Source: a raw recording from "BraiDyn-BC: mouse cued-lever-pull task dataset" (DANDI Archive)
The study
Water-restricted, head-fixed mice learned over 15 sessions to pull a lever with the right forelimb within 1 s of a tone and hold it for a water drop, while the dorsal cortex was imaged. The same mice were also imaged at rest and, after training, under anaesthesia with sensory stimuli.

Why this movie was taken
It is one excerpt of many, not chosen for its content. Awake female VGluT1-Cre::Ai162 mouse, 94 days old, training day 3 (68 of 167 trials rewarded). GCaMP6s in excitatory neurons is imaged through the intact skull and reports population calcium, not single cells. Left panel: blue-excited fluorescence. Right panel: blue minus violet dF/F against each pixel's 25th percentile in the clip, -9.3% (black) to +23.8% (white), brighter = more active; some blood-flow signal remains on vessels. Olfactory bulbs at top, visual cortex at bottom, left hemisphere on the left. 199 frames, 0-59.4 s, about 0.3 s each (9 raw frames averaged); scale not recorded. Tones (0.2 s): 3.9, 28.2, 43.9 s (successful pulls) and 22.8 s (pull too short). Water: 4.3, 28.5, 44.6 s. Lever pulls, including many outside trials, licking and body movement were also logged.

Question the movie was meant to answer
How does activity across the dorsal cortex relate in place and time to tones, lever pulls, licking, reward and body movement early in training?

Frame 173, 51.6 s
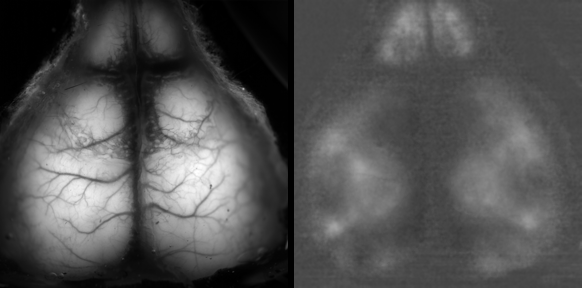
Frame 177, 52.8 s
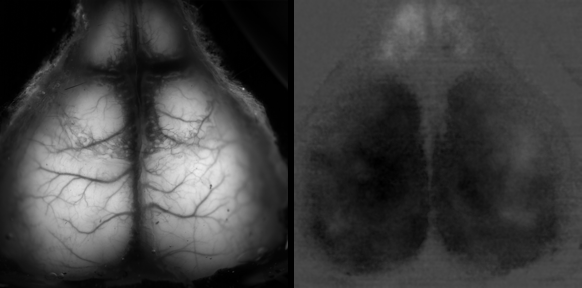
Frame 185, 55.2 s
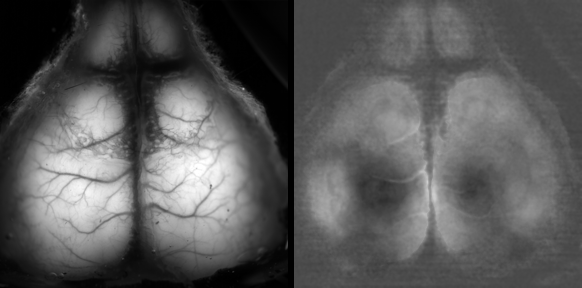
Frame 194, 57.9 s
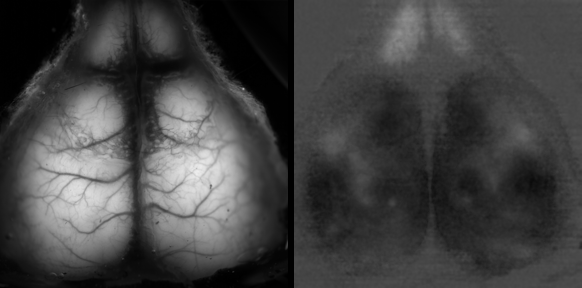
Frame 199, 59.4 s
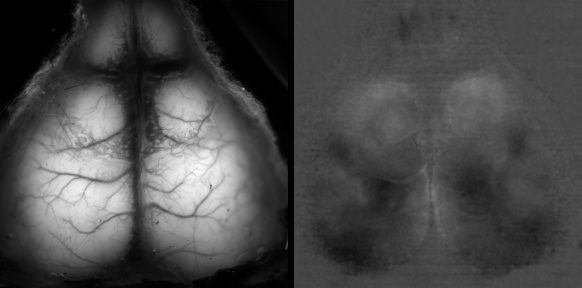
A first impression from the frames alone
A recurring midline-versus-limb opposition appears 2-3 s into a pause and lasts until the next bout. Seen: at 54.3 s medial frontal cortex is raised while paired limb territories are among the lowest regions. The same layout appears at 15.0, 21.9 and 43.8 s, with or without a tone following. The limb territories fall well below the surrounding cortex instead of only returning to it, and the sinking is delayed by seconds after movement stops. Inference: this suggests an actively organised pause state, possibly waiting, motor preparation or active suppression of limb cortex, not only loss of feedback. The depth of the low depends on the 25th-percentile baseline, so the contrast between regions is firmer than the sign.

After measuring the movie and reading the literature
Midline-frontal versus limb cortex opposition in pauses
In six pauses of one mouse's one-minute clip, limb-sensing cortex went low after the mouse stopped pulling and licking while frontal cortex near the midline recovered, and the contrast vanished within a second of the next bout; the limb low fits loss of movement drive plus the blood-flow correction, and the frontal recovery did not exceed chance in three other mice.

First, the limits. The decisive tests of an organised pause state (face video, resting sessions, pauses of unequal length, an independent violet channel) cannot be run here, and the medial frontal part failed to exceed chance in 0 of 3 other mice, that is, it repeated in none.

The pattern itself is real in this clip. In frames 181-184 limb somatosensory-parietal cortex is 7-9% below the clip baseline on both sides while medial frontal cortex is 4-7% above it. The layout returns in six pauses, is weak at 28 s and missing from the 1.1-3.9 s pause. The index averages -6.1 in movement and +4.3 late in pauses, beyond circular-shift chance, and holds when ROIs move by 8 px. It crosses zero 0.6-2.7 s after movement and collapses 0.3-0.8 s after the next onset.

Limb cortex is largely read out by movement: logged pulls, licks and load explain 71% of its variance. When the opposition is strong, corrected limb is still 2.2-2.8 points below that model, which favours suppression; but in uncorrected blue light the shortfall is 0.4-1.0, and the derived violet signal supplies the rest. After the medial trough, limb sinks in 6 of 6 pauses corrected and 4 of 6 in blue. On day 1 in the same mouse, limb minima after movement are no deeper than in most quiet stretches. Active suppression is therefore not shown, nor fully excluded.

Medial frontal cortex dips with the whole cortex and then rises in 6 of 7 pauses (p = 0.022; 0.060 in blue). Cause untested. The index follows time since movement (0.80) better than time to movement (-0.42), but the two are confounded. By design early pulls delay the tone, so waiting is a fair rival.

Across movies, the relative limb fall has the same sign in 4 of 4 awake movies and passes chance in 2. Under anaesthesia the regions move together, r = 0.95.

Could processing make it? The 25th-percentile baseline sets the sign of the limb low; subtraction adds about a third of peak contrast; 0.3 s averaging and GCaMP6s decay set part of the delay; a 60 s excerpt of one mouse limits generality. None makes the opposition itself, which blue light shows alone.

PMC9671502, the nearest paper, already reports reduced activity before self-initiated pulls; PMC10592480 and PMC10120783 report limb cortex driven by locomotion and separate frontal behaviour at rest or stopping. The source text reports regional post-pull differences, not this pause pattern. What is left is a single-mouse medial frontal recovery.

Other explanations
1. Active suppression of limb cortex, about 0.08. For: corrected residual of -2.2 to -4.3 points; limb sinks in 6/6 pauses corrected, 4/6 in blue; PMC9671502 reports motor-cortex inhibition before pulls. Against: residual nearly gone in blue; in the same mouse on day 1, limb minima after 4 load bouts (-6.7 to -8.9) are no deeper than minima in 3 quiet stretches (-6.0 to -8.4), and medial dips too; the last quiet stretch, however, reached only -2.7. Its decisive test (inhibitory or electrical recording) cannot be run here.
2. Waiting or preparation with a medial ramp, about 0.15. For: rise in 6 of 7 pauses; early pulls delay the tone by 3-4 s. Against: index tracks time since movement (Spearman 0.80) better than time until it (-0.42), confounded by similar pause lengths; the 1.1-3.9 s pause lacks it; brief appearance on day 1 with almost no pulling (frame 118); not beyond chance in three other mice.
3. Blood flow as the whole cause, about 0.04. For: derived violet index opposes calcium (r = -0.87) and adds about a third of peak contrast. Against: blue alone shows it, and it reverses in 0.3-0.8 s. Regression on derived violet keeps peaks of +8 to +10, but its slopes are unphysical and it is not an independent channel.
4. Unlogged whisking, posture or grooming: no video, not excluded.
5. Baseline: sets the sign, not the change in contrast.

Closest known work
Nearest: PMC9671502 (opened): widefield calcium, self-initiated lever pulls; activity decreases 3-5 s before pulls, motor-cortex inhibition, limb cortex most informative, large animal differences. Same: low limb/motor signal in the quiet before a pull. Differs: uncued; no medial-versus-limb map in the text read.
PMC10592480 (opened): hindpaw cortex active in locomotion, strong anterior LATERAL frontal fluctuation and anterior-posterior decorrelation at rest. Differs: lateral not medial, longer rest, no lever.
PMC10120783 (opened): S1 most active in steady walk; anterior M2 rises further at spontaneous stopping; cortex below rest level in motorized stopping. Differs: locomotion.
PMC13738511 (opened, abstract only): a rotational mode of resting mouse cortex predicts lever pull to a random cue; maps could not be checked.
Left as new: the medial frontal recovery against a low limb cortex 1-3 s into task pauses, in one mouse.

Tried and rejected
Could not be run: resting sessions, day 15, face video, whole-session baseline, independent violet channel, pauses of unequal length. Run: clipping; blue, derived violet, regression, gain sweep; baseline percentiles (the low percentiles are partly circular because they include the pause frames); movement regression on corrected, blue and violet; circular shifts; ROI jitter; day-1 post-movement against quiet minima; template match r > 0.6 in 28/199 frames main, 5/199 day 1, 2/199 anaesthesia. Corrected from my first draft: I had said blue limb fails to sink in 4 of 6 pauses; it sinks in 4 of 6.

